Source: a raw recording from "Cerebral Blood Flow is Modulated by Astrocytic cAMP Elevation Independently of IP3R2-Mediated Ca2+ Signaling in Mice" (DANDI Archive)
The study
The authors ask whether a rise in cAMP in mouse cortical astrocytes, produced with the blue-light-driven enzyme bPAC, changes vessel diameter, and whether this needs calcium release through IP3R2. Control mice, IP3R2 knockouts, startle and whisker stimulation serve as comparisons.

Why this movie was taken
It is one of several comparison recordings with 2 min of whisker stimulation. Control-group C57BL/6j female, 12 weeks, ketamine-xylazine anaesthesia; what "control" means here is not stated. Somatosensory cortex is seen from above with a one-photon macroscope. Albumin-mScarlet labels blood plasma, so surface vessels are bright. Left: fluorescence. Right: smoothed change from the first 20 s (grey none, white brighter, black dimmer; ±5%). Bright lines along both walls mean widening, dark lines narrowing; one bright and one dark wall is movement. Slow, even brightening of all vessels can come from background bleaching. The clip runs 0 to 318 s in 160 frames, about 2 s apart, each averaging 10 raw frames, so fast changes are blurred. Small sideways shifts were corrected and broad brightness changes divided out. The stimulus start is not stored; scale and depth are not given. Nobody chose this recording for what it shows, so it may be uneventful.

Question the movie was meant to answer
Do surface vessels change in diameter or brightness during a recording with 2 min of whisker stimulation and, if so, which ones, when and in which direction?

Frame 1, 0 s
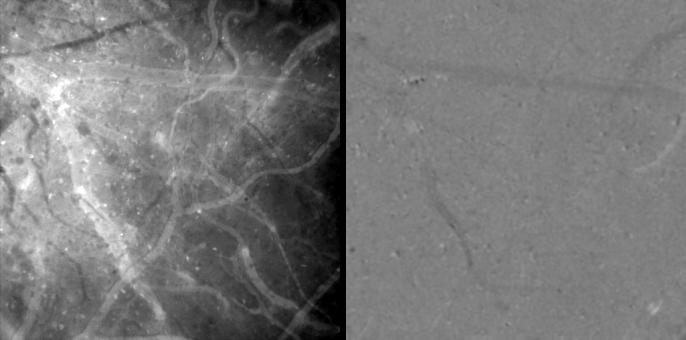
The cortex's surface blood supply is at baseline here. Pial arteries, wrapped in smooth muscle, feed penetrating arterioles, and thinner-walled veins drain the tissue. Albumin-mScarlet stays in the plasma, so it outlines each lumen and leaves out the red cells. The slender, sharp-edged vessel winding in from the edge of the field joins a trunk that crosses the large bright vessel. This branching tree is probably arterial, while the wide, hazier vessels are probably veins, though no wall marker confirms this.

In other work, whisker input excites barrel cortex, and neurons, astrocytes and endothelium together relax arterial muscle within seconds, while veins widen less and more slowly. This recording tests how far sensory drive alone does this, as a comparison for raising astrocyte cAMP directly. Ketamine-xylazine may blunt the response.

The vessels already differ slightly from their own 20 s average: a broad trunk across the upper field is faintly dimmer, a dark streak follows the large bright vein, and the probable artery is a little brighter in its outer segment, near the edge of the field. The artery brightens across its lumen, without clear paired wall lines, so widening is not shown. Small spontaneous fluctuations in tone or plasma content could explain this, as could slight movement or focus drift. Whether stimulation has begun is unknown.

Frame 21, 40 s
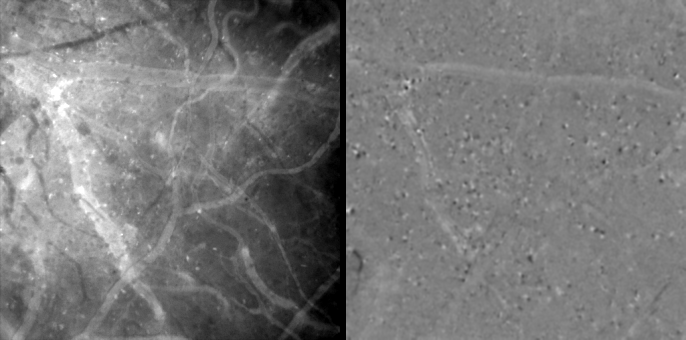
The large veins now carry slightly more plasma signal than in the first 20 s, while the probable artery shows no sustained widening. The broad upper trunk goes from faintly dim to brighter along its length, peaks near 34 s and has eased a little by 40 s. The large bright vein switches from a dark streak at 6 s to a bright one by 14 s, then stays patchily brighter. Because these streaks run lengthwise inside the lumen, they probably mark parallel streams from different tributaries whose red-cell content or flow varies. Slight venous swelling is possible, but clear paired wall lines are missing. Bleaching of the background alone would brighten all vessels more evenly.

The artery's early brightening was gone by 6 s and has since only flickered, which supports a spontaneous fluctuation. Paired bright and dark specks spread through the tissue after 20 s, pointing to small movement or focus drift that could add to the vein signal. With stimulus timing unknown, none of this can be assigned to the whiskers.

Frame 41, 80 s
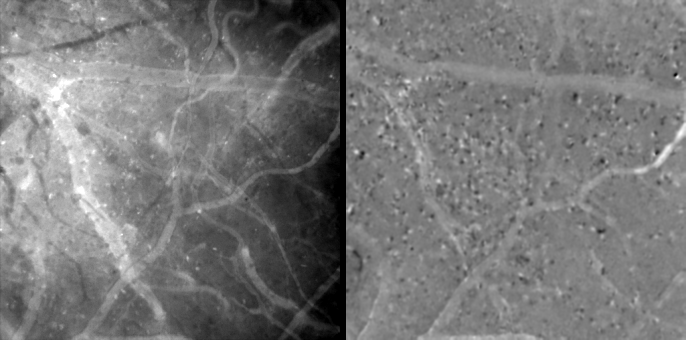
The arterial network now dilates almost in unison. Between 64 and 68 s the winding artery, the trunk it joins, a tortuous branch crossing the upper trunk and separate vessels near the margins of the field all brighten. Along the trunk and several marginal vessels the gain forms paired bright wall lines, and the profiles of the winding artery and trunk broaden by about 3–6%, so smooth muscle has very probably relaxed. In rats, forepaw stimulation dilates pial arteries by about 7% within 3 s, partly through gap junctions (PMC6286957); conduction could likewise coordinate these segments.

The network peaks at 68–70 s and loses about half its gain by 76 s, the tortuous branch losing all of it. Only the outer segment of the winding artery climbs back towards its peak by 80 s, so tone there differs from its continuation, or fewer red cells add to its signal.

The large bright vein gains plasma signal alongside and peaks near 70 s, whereas the upper trunk barely changes. A weaker rise at 54 s, mainly in the outer segment, had faded by 60 s, so spontaneous changes occur too. The stimulus start is not stored, but another recording from this mouse and one from a second mouse show arteries brightening at the same moment. Whisker onset near 64 s is therefore probable.

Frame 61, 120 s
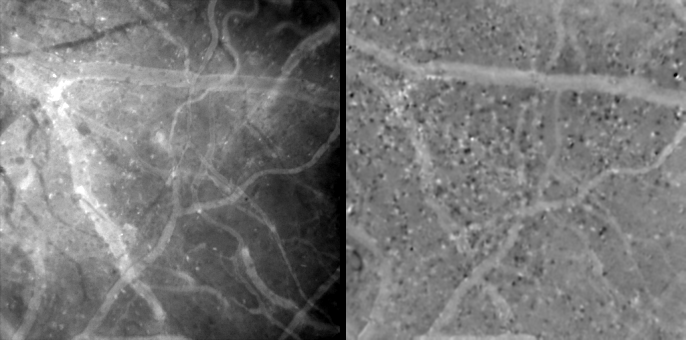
The arteries hold a partial dilation after their early peak. Away from the outer segment, their excess plasma signal settles at about three quarters of the peak, the trunk's walls stay brighter than before the 64 s step, and its profile remains about 2% wider, so muscle tone has stayed lowered. A peak followed by a lower plateau is what continued sensory drive could produce. The tortuous branch, which had faded by 74 s, recovers gradually from 80 to 98 s.

The outer segment of the winding artery behaves differently: it stays strong to about 86 s, then loses about half its excess by 94 s, so its second peak was local, from tone or from red-cell content.

The upper trunk, probably a vein, keeps gaining plasma signal without measurable widening. By 94–100 s the gain is clearer beyond the point where slender vessels meet it, and from about 104 to 120 s its whole length brightens. Tributaries delivering blood with fewer red cells would fit, as arterial dilation speeds flow through the tissue. Background bleaching probably contributes a slow gain to many vessels, but it should not favour one trunk within 15 s. The large bright vein only fluctuates.

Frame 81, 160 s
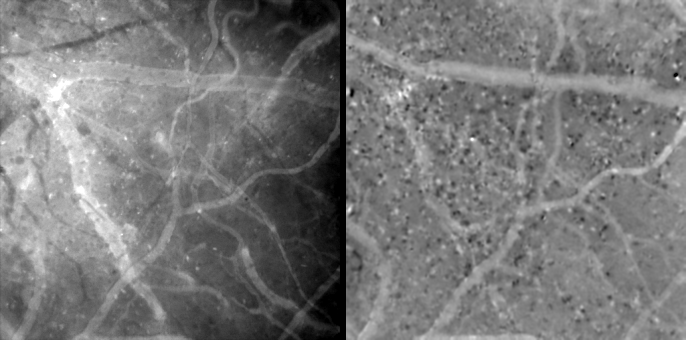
The arterial network keeps its plateau, so the lowered tone persists. Excess plasma signal in the trunk and marginal arteries dips slightly at 120–128 s, recovers by about 136 s and then holds, with no return to the level before the 64 s step. Sustained relaxation of smooth muscle is the likeliest cause, with slow bleaching adding a small upward drift.

The outer segment of the winding artery does not build steadily. It fluctuates around a modest excess, with a brief rise near 140 s, and jumps only at 160 s. The inner stretch gains slowly. A jump seen at the last moment is too brief to call a second episode; local tone or a change in red-cell content could produce it, and its profile does not widen with it.

The upper trunk rises a little further to about 130 s and then levels off, so it does not follow the outer segment. The large vein remains patchy; growing bright and dark specks near its junction indicate slight movement or focus drift. Slender vessels and fine side branches also stand out gradually, which fits bleaching as well as filling.

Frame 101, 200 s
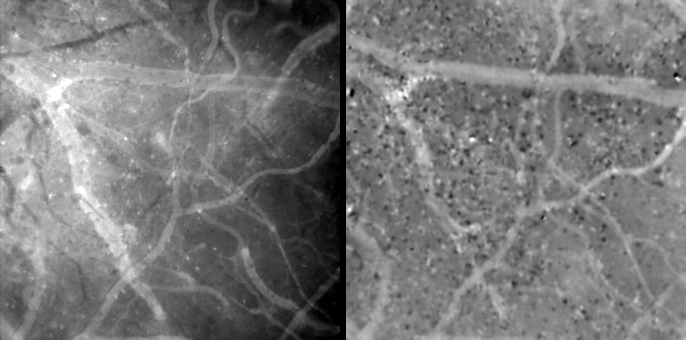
The arteries regain tone from about 186–188 s. Plasma signal drops along the walls of the trunk and in the marginal arteries, then falls further by 200 s; the trunk walls lose about half their excess. Compared with the preceding seconds, paired dark lines run along the trunk and some marginal vessels, which indicates narrowing by contracting muscle better than it does bleaching or sideways movement. The arteries stay somewhat brighter than before the 64 s dilation, so recovery is partial or slow drift adds to it.

This fall comes about 120 s after that dilation, matching the stated 2 min of stimulation. Another recording from this mouse and one from a second mouse show arterial signal falling at the same time, so the end of whisker drive is the probable cause.

The outer segment of the winding artery departs from the rest: it fluctuates, peaks at 194 s while the trunk and inner stretch are dimming, and is partly down by 200 s. Its profile does not widen at that peak, so fewer red cells are at least as likely as local dilation.

The upper trunk dips slightly at 190–196 s. The large bright vein regains signal unevenly by 200 s, with specks near its junction leaving shifting plasma streams or movement as explanations.

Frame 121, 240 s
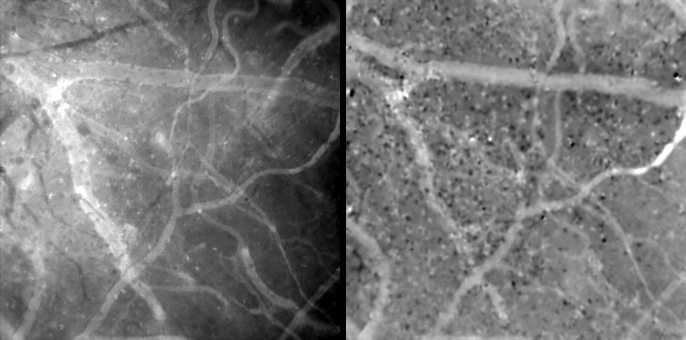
The arterial network brightens briefly together at 206–208 s, then separates from its outer segment. The trunk walls, marginal arteries, tortuous branch and winding artery all gain plasma signal at 206 s, so this peak is network-wide and fits a short, shared loss of tone. The companion recordings show no common event then, which makes a spontaneous fluctuation likely. Most of the tree afterwards stays slightly above its 200 s level.

The outer segment eases by 214 s, recovers unevenly, then climbs alone from about 226 s to roughly 6% above its starting brightness by 238 s. The gain fades past the bend. Its contrast against the tissue has now risen by more than half since the start, while its profile remains only about 5% wider and does not broaden during this climb. A wider lumen alone would brighten far less, so fewer red cells in the column of plasma are the likelier main cause. The band looks thicker at 240 s mainly because the signal passes the display's 5% limit. Dim surroundings may exaggerate the percentage, but the upper trunk reaches the same edge without such a rise.

The upper trunk gains modestly rather than holding level, and the large vein stays patchy, so slow bleaching and shifting red-cell content remain possible there.

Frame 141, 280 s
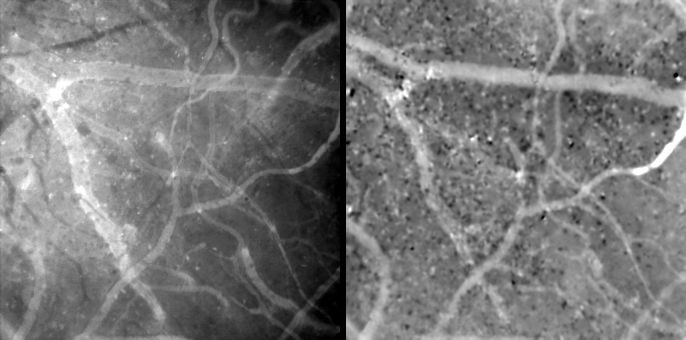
The outer segment of the winding artery keeps climbing instead of levelling off. Its brightness eases from about 6.5% to 5% above the start near 248 s, then rises to about 8% by 260 s and 9.5% by 276 s, well beyond the display's limit. The gain falls off past the bend, where the inner stretch stays near 2%.

The segment's contrast has about doubled or more since the start, yet its profile is only about 5–8% wider. Slight local relaxation of muscle may contribute, but a falling red-cell content fits the size of the change better, since plasma brightens wherever fewer cells exclude it. At a vessel fork red cells can divide unequally, so a segment may carry mostly plasma while its neighbour does not. The fine side branch near the bend flashes at 272–274 s and is fainter by 278–280 s, as if a brief stream of red-cell-poor plasma had entered it.

The trunk and marginal arteries change little, so this is not a renewed dilation of the network. A slow drift in how flow and red cells are shared is therefore likelier than regular vasomotion. The upper trunk and large vein gain only modestly, consistent with slow bleaching plus small local changes.

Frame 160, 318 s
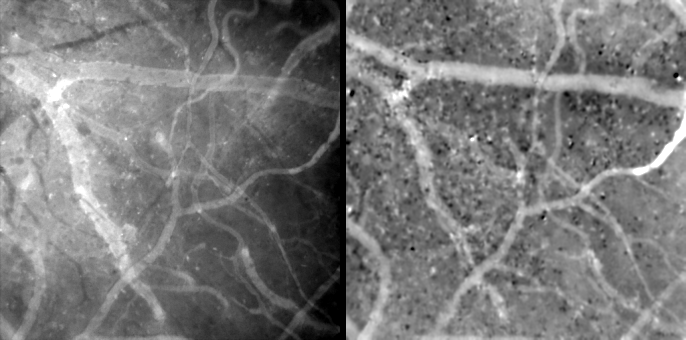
The outer segment of the winding artery stays bright to the end but still fluctuates: it nears 10% above its start around 290 s, eases to about 8% near 300 s, recovers to over 10% by 308 s and ends near 9%. Its profile is about 10% wider at most, while its contrast has at least doubled, so slight relaxation of muscle can explain only part of the gain and fewer red cells probably explain most. The fine side branch at the bend brightens again at 284–288 s and 306–316 s, which fits intermittent red-cell-poor plasma leaving that segment. The gain still drops sharply past the bend.

The upper trunk gains within about 10 s near 284–292 s, and the marginal arteries brighten a little at about the same time. That is quicker than bleaching alone should be, although bleaching may explain the slower drift shared with the large vein.

Overall, the arterial tree widened abruptly at 64–68 s, held a partial dilation and narrowed from about 186 s. That 2 min course, matched in companion recordings, makes a whisker-evoked response probable despite the unstored onset. The late rise in one segment follows none of this timing and is probably separate.

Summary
Pial arteries set cortical inflow through smooth-muscle tone, and thinner-walled veins collect the outflow. Plasma albumin-mScarlet fills each lumen, so its signal rises when a vessel widens, but also when red cells become fewer. Early on, the vessels only flickered: the broad upper trunk, probably a vein, went from faintly dim to brighter by about 34 s, and lengthwise streaks changed in the large bright vein. At 64–68 s the probable arterial tree dilated almost in unison, with paired bright wall lines along its trunk and profiles about 3–6% broader. It peaked at 68–70 s, lost about half its gain by 76 s, then held a partial dilation until about 186 s, when the walls dimmed and the trunk narrowed. A brief network-wide rise followed at 206–208 s. The outer segment of the winding artery followed its own course, peaking at 80, 194 and 206 s and then climbing from about 226 s to 8–10% above its start. Its profile widened by 10% at most while its contrast at least doubled, so fewer red cells probably explain most of that rise. The upper trunk gained in steps on a slow rise; background bleaching probably adds to the drift shared by many vessels.

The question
Yes. The probable arteries widened at 64–68 s, stayed partly dilated and narrowed from about 186 s, although they did not fully return to their starting brightness. The large vein brightened near 70 s, and the upper trunk brightened later and without measurable widening. Stimulus onset is not stored, but the response lasts 2 min, as the stimulation did, and arterial signal rises and falls at the same times in another recording from this mouse and in one from a second mouse. Whisker drive is therefore the probable cause. The late brightening of the outer segment does not fit that timing.

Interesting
1. The arterial response has an early peak, a partial relapse and a plateau. Fast neuronal signals may start the dilation and slower ones, perhaps astrocytic, sustain it. Confidence is high for the time course and low for the mechanism. Recorded stimulus times, repeated trials and blocking each pathway would test it.

2. The outer arterial segment roughly doubles its contrast with little widening, and a fine branch beside it flashes intermittently. Red cells may be dividing unequally at nearby forks, leaving this segment mostly plasma; a change in local background could contribute. Confidence is moderate. Line scans of red-cell flux and diameter on both sides of the bend would test it.

3. The upper trunk brightens in steps, at one point more clearly beyond its junction with slender vessels. Tributaries differing in red-cell content may supply parallel streams. Confidence is low, since bleaching and small movements overlap with it. Fast imaging with labelled red cells would test it.

